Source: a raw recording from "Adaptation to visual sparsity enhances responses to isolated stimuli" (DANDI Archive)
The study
The authors use two-photon imaging of genetically targeted neurons in the optic lobe of living, head-fixed flies viewing light and dark patterns, and ask how the motion-vision pathways adapt to stimulus sparsity, that is, whether contrast changes are rare and isolated or dense. The optic lobe is built of repeating columns serving neighbouring points of the visual field.

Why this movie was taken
It is one of many recordings covering several cell types and flies, not chosen for what it shows. Tm2 neurons (OFF-pathway medulla cells) express GCaMP6f (brighter = more calcium) in a 2-7-day-old female (R28D05AD, R82F12DBD drivers). One optical plane. Top: fluorescence, fixed contrast, background subtracted. Bottom: difference from each pixel's median in this clip (grey none, white brighter, black dimmer), more smoothed. First minute (0 to 59.69 s) of a 15 min recording; 195 frames, each averaging 4 raw frames, about 0.31 s apart at the stated 13 frames/s (the file also carries a conflicting rate of 3). Stimulus identity and times, and spatial scale, are not recorded. Speckle is photon noise; paired black and white edges may be motion; faint stripes may be stray stimulus light. Bleaching uncorrected; the view may be rotated or mirrored.

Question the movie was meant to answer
Does calcium in Tm2 neurons change during visual stimulation, where, when, and together or separately across the field?

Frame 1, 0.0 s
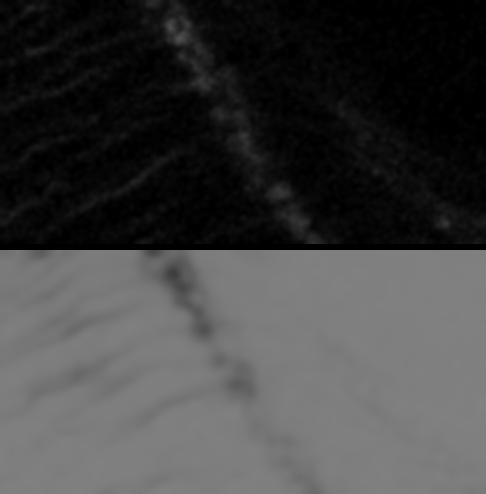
Tm2 neurons are columnar OFF-pathway cells, each serving about one point of the visual field. From other work, L2 lamina neurons contact Tm2 in an outer medulla layer (PMC4496578). Tm2 calcium rises to dark bars and falls to bright ones (PMC8371135), and Tm2 terminals in the lobula contact the T5 direction-selective cells (PMC6338461). The experiment asks whether these responses adapt when contrast changes are dense rather than rare. GCaMP6f reports the calcium, but smooths fast transients.

The thin, roughly parallel processes are probably Tm2 axon shafts from neighbouring medulla columns, running toward a beaded layer where the arbors of many columns sit side by side. The fainter second band beyond it is probably the bundle of Tm2 axons leaving through the second optic chiasm toward the lobula, as in other work (PMC6797552). Mi1 cells, which stay within the medulla, show no such band in a comparable recording. The beaded layer is therefore probably an inner medulla arbor layer rather than the lobula terminals, although a single plane cannot prove it.

The beaded layer and many processes begin below their clip median, most strongly in the upper stretch. This does not show resting calcium, because first-minute recordings from two other flies also open dim, so part of it probably comes from how a recording starts.

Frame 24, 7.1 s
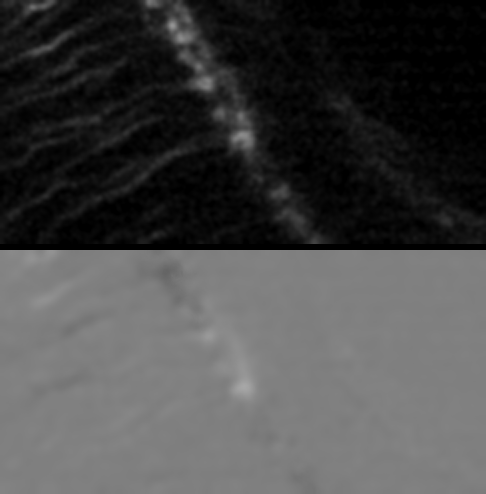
Calcium is high along the Tm2 row for about four seconds, drops everywhere at one moment, and then fades in different columns at different times. The lower stretch is raised within 0.6 s and the upper stretch by about 2.5-3.7 s. At 4.3 s beads and processes together lose roughly a third of their signal within one sample. The lower beads recover at 4.6 s, and the middle beads and upper processes follow at 4.9 s. By 7.1 s the lowest and uppermost beads are near or below their median, while a bead midway along stays high with the process running toward it, probably part of the same cell.

The opening minutes of two other flies, one with Tm2 and one with Tm1 labelled, also drop in the 4.3 s sample, so the cause is probably the experiment's own timing rather than one fly's movement. Light returning after darkness would fit, because Tm2 calcium falls to brightening in other work (PMC8371135), but an instrument event remains possible. The ordered recovery resembles drive passing from lower to upper columns.

The height and length of the early elevation are uncertain: a somewhat different set of processes is in focus for the first five seconds or so, as the tissue or focus settles. The second band also rises, most at 4.9 s.

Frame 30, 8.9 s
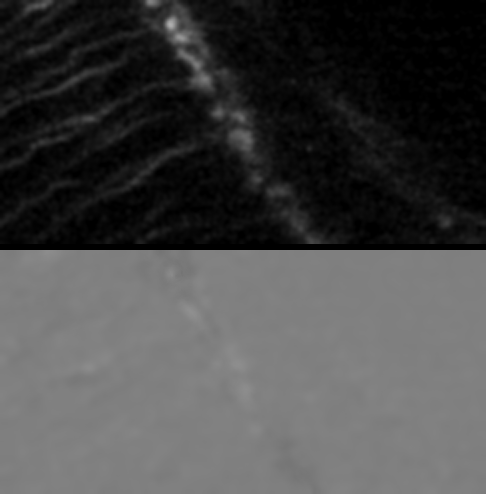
A brief calcium transient sweeps along the row of Tm2 columns. At 7.4 s the upper beads and their processes are already strongly raised while the lowest beads are still near baseline; by 7.7 s the lower beads peak, along with a process leading into them, as the upper ones decline. Sideways or focus movement would not readily produce this ordered rise and fall.

Because Tm2 columns map neighbouring visual points, the likeliest cause is a dark edge or object crossing their receptive fields, driving L2 and then each Tm2 in turn. Separate, nearly simultaneous dimming at several points is also possible.

The processes fade sooner than most beads, probably because thin neurites clear calcium faster. Most of the signal is gone by 8.6 s and the layer is near its median at 8.9 s, as expected for GCaMP6f after a short input. This supports sustained or repeated drive during the earlier, longer elevation. The second band also rises faintly at 7.4 s.

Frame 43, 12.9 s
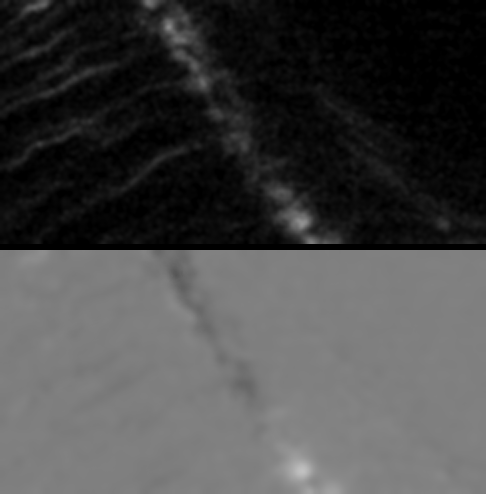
Calcium in Tm2 neurons first stays low across the row, then rises in two small groups of columns at separate times. The midlayer bead that was slightly raised fades to below its median by 11.1 s, and most of the layer hovers near or below its median until 11.7 s, with only weak, edge-paired changes that may be movement.

At 12.3 s a short stretch of upper beads brightens together with a process running toward it, probably parts of the same few cells. By 12.9 s these have fallen back and the lowest beads are strongly raised, while the beads between stay below their median at both times.

That gap suggests local dimming at separate visual points, each exciting its own columns through L2, rather than one edge passing along the row, although a very brief rise between samples could be missed. It also makes separate dimmings more plausible for the earlier sweep. The dim upper layer may be at resting calcium or inhibited by light; the second band shows no matching rise.

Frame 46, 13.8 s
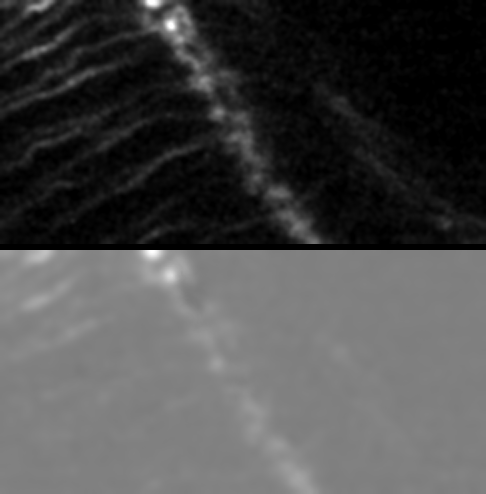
Calcium now rises through the row of Tm2 columns in order, from the lowest beads to the uppermost, opposite to the sweep at 7.4-7.7 s. The lowest beads, raised at 12.9 s, are joined by the whole lower half by 13.2 s, along with the processes beneath them, while the upper beads stay below their median. By 13.5 s the upper beads and their processes peak as the lower ones fall, and at 13.8 s the strongest signal remains in the uppermost columns.

This probably reflects a dark edge or object crossing neighbouring receptive fields, exciting each column through L2. Closely timed separate dimmings remain possible. The reversed order argues against a fixed delay among cells. In other work Tm2 is not itself direction selective; T5 uses the timing of its inputs.

The 12.9 s rise therefore looks like the front of this wave, not an isolated local dimming. The second band rises only faintly.

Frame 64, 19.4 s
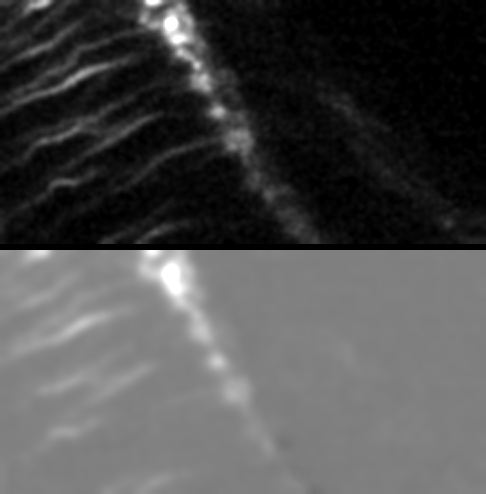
After the wave, Tm2 neurons return to low calcium for several seconds, and then many columns are driven again, more strongly than at 13.8 s. By 14.8 s the uppermost columns have lost their signal. The upper and middle beads then sit slightly below their median through 18.5 s. This is probably resting calcium, since the median includes active periods, though inhibition by light is possible.

At 18.5 s only a few uppermost beads lift faintly, together with a small shift of the tissue. By 19.4 s the layer is raised from its upper end to past the middle, weakening downward, while the lowest beads stay near their median. An OFF edge entering at the upper columns' visual points, as at 7.4 s, would explain this, but dimming limited to those points would too.

Several processes are raised as well, including one that looks low in the field although the lowest beads are not. Processes approach the layer obliquely, so that one heads for the middle of the row, while the process joined to the lowest beads is still near baseline. The second band rises by about a third, so the axons leaving these columns probably carry the signal too.

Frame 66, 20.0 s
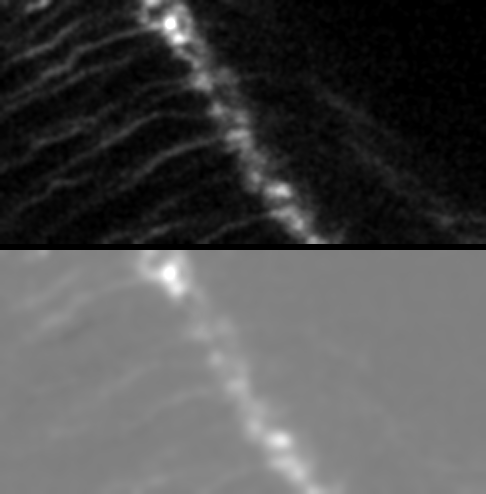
The OFF drive reaches the rest of the Tm2 row, and calcium then begins to fall throughout. At 19.7 s the lower beads, near their median a moment before, rise strongly to about six times above baseline, while the uppermost remain high. By 20.0 s the whole layer is declining, with the weakest remaining signal in the upper-middle columns and the strongest in the uppermost beads and a lower cluster.

The spread from upper to lower columns fits an edge moving as at 7.4 s, and makes dimming limited to the upper visual points unlikely. Broad dimming with slightly different onsets is still possible, because the overlap is large. The uppermost beads may stay raised because they peaked higher or their input lasted longer.

The process joined to the lowest beads, still flat at 19.4 s, rises with them at 19.7 s, so axon and arbor of one column share their onset within the sampling. The low process that rose earlier therefore probably belongs to a higher column, and is not evidence that thin neurites lead. Some segments near the beads become clearer as others fade, so a small focus shift may contribute. The second band stays about a third above its level before the wave.

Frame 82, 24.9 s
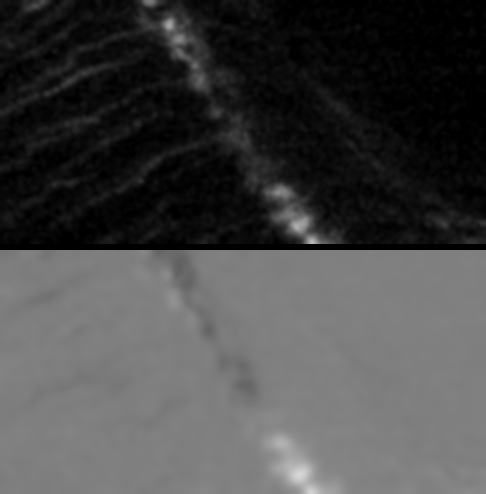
Mid-row Tm2 cells are driven a second time as the wave fades; the row then falls quiet, and the lowest columns rise again alone. At 20.3 s the middle beads more than double, back to about three times above baseline, together with the processes joined to them, while the uppermost beads keep falling and the lower ones hold level. Matching rises in bead and axon point to renewed local OFF drive, or a dip caused by a brief focus change at 20.0 s. The uppermost beads are near their median by 20.9 s, and the middle and lower beads keep a weak signal until about 21.5 s. The early upper fall fits drive that reached those columns first, but the second mid-row rise makes the order of fall a weak guide to stimulus direction.

From 22.5 to 24.0 s the row sits near or below its median, with edge-paired changes that are probably movement. By 24.9 s the lowest beads are strongly raised and the rest are not, so L2 is probably relaying dimming at those visual points only. This resembles 12.9 s, before the upward wave, but local dimming fits equally well so far.

The processes in view rise at most weakly at this moment, so the first cells driven probably meet the row at or beyond the edge of the field. The second band stays quiet.

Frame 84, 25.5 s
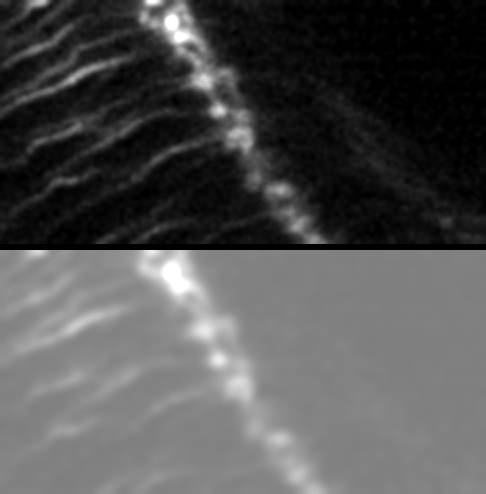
OFF excitation now travels up the Tm2 row from the lowest columns to the uppermost. At 25.2 s the lower and middle beads are strongly raised and the upper beads are beginning to rise, while the uppermost stay near their median. By 25.5 s the uppermost beads peak as the lower ones fall. The 24.9 s rise was therefore probably the front of this wave, not a purely local dimming.

The processes follow the same order, low ones at 25.2 s and upper ones at 25.5 s, alongside the beads they run toward. They probably belong to those columns, and here they show no consistent lead over the beads.

This repeats the upward wave from 12.9 s almost exactly 12 s later, as the downward wave at 19.4 s followed the one at 7.4 s, so waves come about every 6 s in alternating directions. Mi1 cells in another fly show waves alternating at the same pace, so an external stimulus, such as an edge or bar sweeping back and forth, is much likelier than activity made by these cells. L2 would relay each local dimming. The second band rises by about half at 25.5 s, with the uppermost beads, as expected if it carries axons from those columns.

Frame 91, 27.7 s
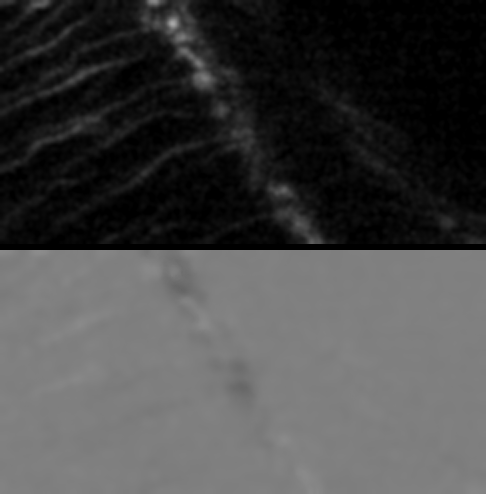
Calcium drains from the whole Tm2 row after the upward wave, but not in the order it rose. The uppermost beads, last to peak, drop from their strongest signal to near their median by 25.8 s, while the middle and lower beads stay moderately raised. These fade more gradually, with only scattered weak signal at 26.5 s, and most of the row is near or below its median by 27.1-27.7 s.

The slower fall fits input ending, calcium being cleared and GCaMP6f releasing it. The abrupt upper loss may reflect brief input or inhibition as the light returns there, but a focus shift probably contributes, because those beads and their processes partly recover together at 26.2 s.

The uppermost columns also faded first after the downward wave, so they lose their signal early whichever way the drive travels. The order of rise is therefore the better guide to stimulus direction. The second band sinks back over about a second.

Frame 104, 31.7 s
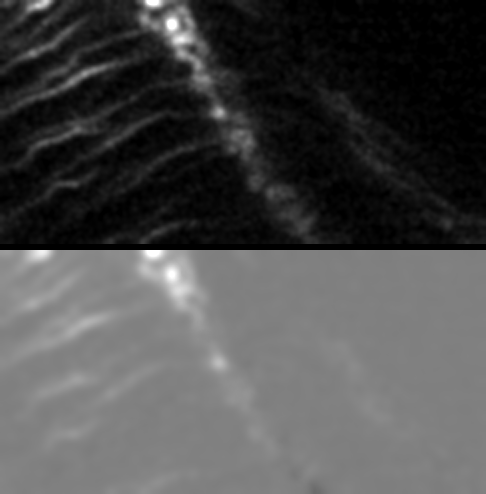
OFF drive returns to the upper Tm2 columns after several more seconds of low calcium. Through 30.5 s the row stays near its median, apart from a short stretch of upper beads that lifts weakly from time to time beside a dim neighbour, either slight movement or weak local drive. The upper beads flicker up at 31.1 s while the middle ones are below their median, but most of that rise has gone by 31.4 s, so it is not yet the wave. By 31.7 s the upper beads are strongly raised and the signal weakens downward, with the lowest beads not yet responding.

This is a third onset from the upper end, again about 12 s after the last, so a repeating stimulus relayed through L2 is now more convincing.

One mid-row bead brightens with the process running toward it, probably one cell. The next process down hardly changes, yet one lower in the field rises before the lowest beads, as at 19.4 s. Its oblique course leads toward the middle of the row, so it probably serves a higher column and leaves the plane before reaching it. The second band rises by about half.

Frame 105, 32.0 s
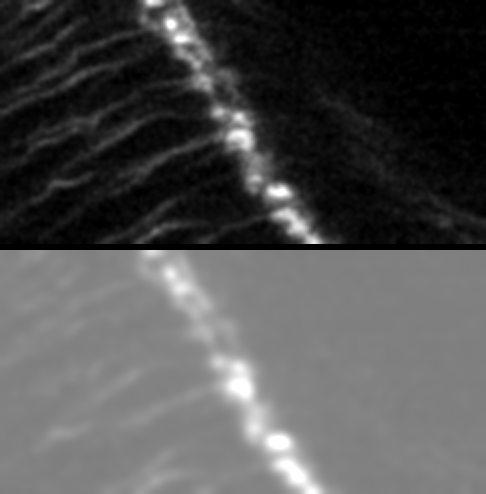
OFF drive has now reached the lower Tm2 columns, completing the third downward wave. The lowest beads, near their median at 31.7 s, become the most strongly raised by 32.0 s, while the uppermost beads are past their peak but still elevated. The same handover occurred at 19.4-19.7 s, about 12 s earlier, so a repeating dark edge relayed through L2 remains the likeliest cause. Dimming confined to the upper visual points no longer fits.

The process that hardly changed at 31.7 s now brightens together with the bead it joins, and another appears leading into the lowest beads. These look like single cells whose axon and bead rise within the same sample. The upper processes are already fading faster than their beads.

Response strength is uneven: a weaker stretch lies between two strongly raised lower groups, perhaps because of expression or how the plane cuts each arbor. The second band has already lost more than half of its rise while the lower beads peak, so its visible axons probably follow the upper columns.

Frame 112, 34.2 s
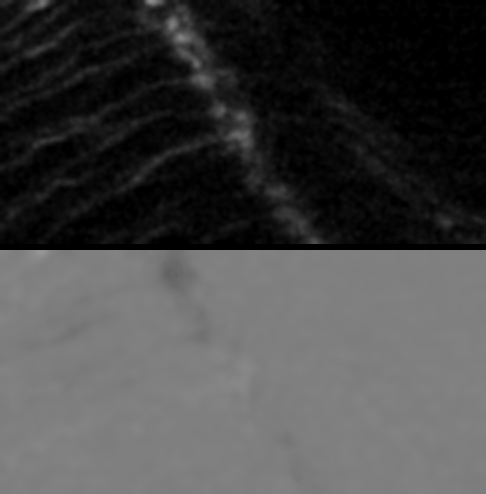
Tm2 neurons clear their calcium within about a second of the downward wave, so the OFF drive was probably brief. The upper-middle columns are near their median by 32.3 s, while the uppermost and lowest beads stay raised. The lowest, which rose last, are still moderately raised at 32.6 s and near their median by 33.2 s, a pace plausible for GCaMP6f after short input.

The early gap in the upper-middle columns repeats the pattern at 20.0 s, at the same stage of the wave. It may therefore reflect the stimulus or those cells' response strength.

A few mid-row Tm2 cells are then driven on their own. At 33.5-33.8 s the middle beads rise to about double their baseline, and the process heading for the middle of the row climbs toward wave strength, while the uppermost and lowest beads stay near baseline; all have fallen by 34.2 s. The tissue is almost still at this time and beads and processes rise together, so local calcium entry is likelier than movement. It does not spread along the row, so it is probably weak local dimming relayed by L2, or spontaneous input, rather than a new wave. The upper beads end slightly below their median, probably near resting calcium. The second band shows no clear response.

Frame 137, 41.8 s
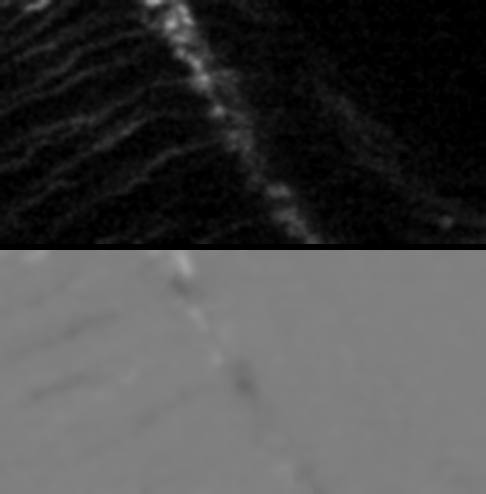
Another full OFF wave runs up the Tm2 row, preceded by local drive to the middle columns. At 35.4 s the upper-middle and middle beads are moderately raised with several processes, while the uppermost and lowest change little. It follows a similar local rise about 1.6 s before, in the same part of the row, so the same cells were probably driven twice. By 36.6 s the middle cluster has fallen and only a weak upper-middle signal remains.

At 37.2 s the lowest beads rise alone. By 37.5 s the lower and middle beads are strongly raised, to about four times above baseline in the lowest, while the uppermost stay near theirs. At 37.8 s the uppermost beads and their processes peak as the lower ones fall, and most of the signal is gone by 38.2 s. This upward wave comes 12 s after the one at 25.2-25.5 s, so the repeating sequence holds. It is weaker than the earlier waves in the lower columns, which may reflect the stimulus, sampling or a changed response.

One process brightens at 39.4 s without a matching rise in the nearby beads, so its arbor may lie out of plane. By 40.6-41.8 s most columns are near or below their median. The second band rises by about a quarter with the uppermost beads.

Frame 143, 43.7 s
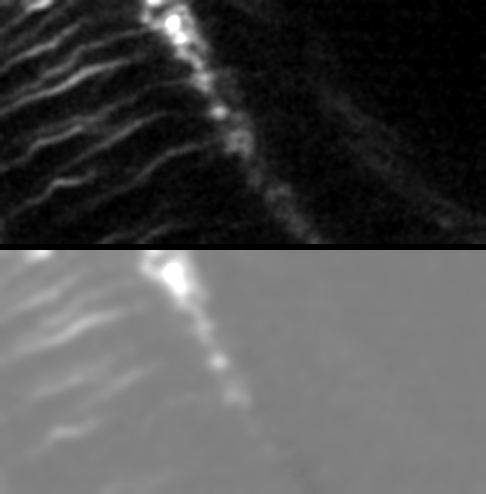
OFF drive returns to the upper Tm2 columns after nearly two more seconds of low calcium. Through 43.4 s the row stays close to its median, with small bright-dark pairs in the upper beads that come and go, so probably movement. By 43.7 s, within one sample, the uppermost beads are very strongly raised, the signal weakens past the middle, and the lowest beads remain near their median.

This is the fourth onset from the upper end, again 12 s after the last, so the extra mid-row activity at 35.4 s did not reset the rhythm. That favours an external stimulus relayed through L2 over activity generated by the cells. The upper beads rise to about three times their baseline, as much as at 19.4 s, so no adaptation appears over these repeats.

The same mid-row bead and its process brighten together as at 31.7 s, while the next process down again changes little and one lower in the field rises clearly. That repeat supports fixed wiring, with the lower process running obliquely to serve a higher column. The second band rises by about 40 per cent in the same sample.

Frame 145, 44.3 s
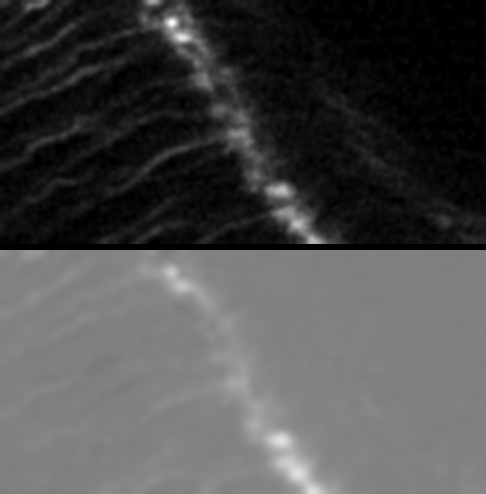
The fourth OFF wave reaches the lower Tm2 columns, then calcium falls along the whole row within one sample. At 44.0 s the lower beads, near their median at 43.7 s, are among the most strongly raised, the middle ones have also climbed, and the uppermost are still high. By 44.3 s all are falling, with most signal left in the uppermost beads and the lower cluster. Such a quick fall suggests brief L2 drive, though a small focus shift could exaggerate it.

The weak upper-middle stretch appears at the same stage as at 20.0 and 32.3 s, so it probably reflects the stimulus or a stable difference among columns more than chance focus changes.

The process that barely changed at 43.7 s brightens with its mid-row bead at 44.0 s. The lower process that rose early is already fading as the lowest beads peak, as expected if it serves a higher column, although faster clearance in thin neurites could contribute. The second band stays modestly raised, by about 20-30 per cent.

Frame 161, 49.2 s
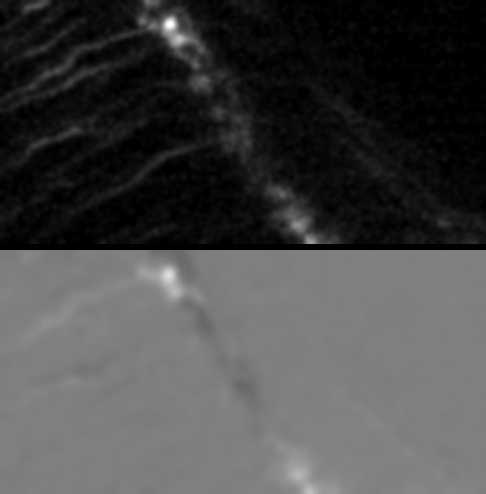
The Tm2 row holds part of its signal for a while after the downward wave, drains, and stays quiet until OFF drive returns to the lowest columns. After the drop at 44.3 s the middle beads climb slightly again, and the lower ones stay at about two to two and a half times above baseline through 44.9 s. This slow tail resembles the second mid-row rise at 20.3 s and suggests that input continued there, though small focus changes may add to it. The middle and lower beads are still moderately raised at 45.2 s, fade by 45.8 s, and most of the row is near its median from 46.8 to 48.3 s.

By 49.2 s the lowest beads are strongly raised while the middle ones stay near or below their median. This matches 12.9, 24.9 and 37.2 s, on the 12 s rhythm, so it is probably the front of another upward wave relayed through L2, though no spread is visible yet.

The uppermost beads and one of their processes are raised at the same moment, unlike at 12.9 and 24.9 s. They also dipped at 45.2 s and recovered at 45.8 s. The tissue is shifting slightly, so movement probably contributes, but separate dimming at those visual points cannot be excluded. The second band shows no clear response.

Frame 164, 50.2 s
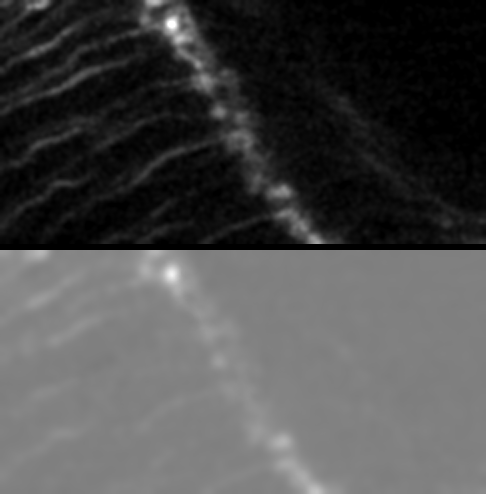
OFF drive sweeps up the Tm2 row again, so the 49.2 s rise in the lowest beads was the front of an upward wave. By 49.5 s the lower beads peak and the middle ones are strongly raised, while the uppermost are near or below their median. At 49.8 s the uppermost beads and their processes peak as the lower beads fall, and by 50.2 s calcium is falling along the whole row.

The wave comes 12 s after the one at 37.2-37.8 s and 24 s after the one at 25.2-25.5 s. Its lower-column peak, about six times above baseline, is at least as high as in any earlier upward wave, so the weaker wave before it did not mark a lasting decline, and no adaptation appears. A repeating dark edge relayed through L2 remains likeliest.

The early upper rise vanished before the wave arrived, so it was probably movement or separate brief drive, not part of the front.

The process joining the mid-row bead is clearer at 49.8 s, after its bead is already bright, so axons do not consistently lead their beads. One process low in the field also peaks only then, as expected if it runs obliquely to a higher column. The second band rises by about a third with the uppermost beads.

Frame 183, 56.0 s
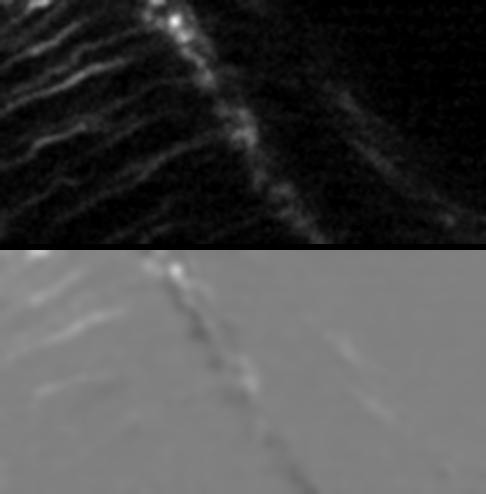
Calcium drains from the Tm2 row after the upward wave, and the upper columns then begin to rise again about when the next downward wave is due. At 51.1 s the lower beads are near their median while the upper beads and several processes stay raised. By 52.0 s the uppermost beads have dropped below their median and a middle stretch is weakly raised instead. The tissue is nearly still then, so this could be brief local OFF drive through L2, as suggested at 35.4 s. It fades by 54.2-55.1 s, leaving most of the row at or below its median.

The uppermost processes are already strongly raised at 55.7 s. At 56.0 s they remain so and the uppermost beads are raised, while the lowest beads stay below their median. The 12 s rhythm fits the front of a fifth downward wave; the beads respond less than at 43.7 s, but the uppermost processes come close. A shift clearly contributes: the layer brightens along one side and dims along the other, and the second band sharpens. The smaller bead signal is therefore not good evidence of adaptation. The second band's rise could be partly the shift and partly axonal calcium, since it also rose at the start of the earlier downward waves.

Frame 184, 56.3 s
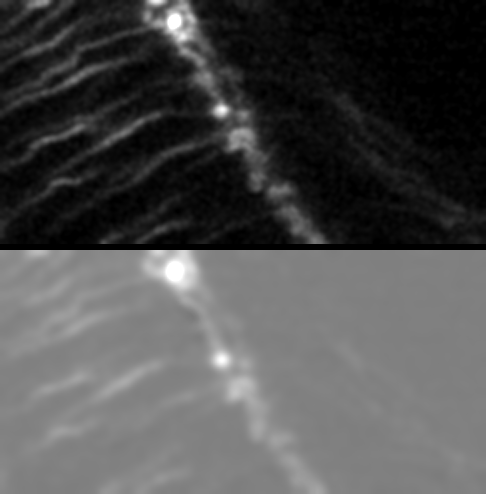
The fifth OFF wave now runs down the whole Tm2 row, so the weak upper rise at 56.0 s was its early front, partly obscured by the tissue shift. The uppermost beads become very strongly raised, and the lower beads, below their median one sample earlier, are moderately raised. The 12 s rhythm continues, as expected if L2 relays a repeating dark edge. The upper beads again reach about three times their baseline, so no adaptation appears there; the weaker lower response may not have peaked yet.

The tissue is still displaced, but the layer brightens across its whole width instead of dimming along one side, so most of this rise is probably calcium. The second band stays raised at about the same level as a moment before, so its rise was not purely the shift.

One compact mid-row bead goes from dim to very bright as the process running toward it brightens about as strongly, so they are probably one strongly driven cell. The uppermost processes, which rose ahead of their beads, hold their level while the beads climb; they probably come from columns nearer the end of the row where the drive arrived first.

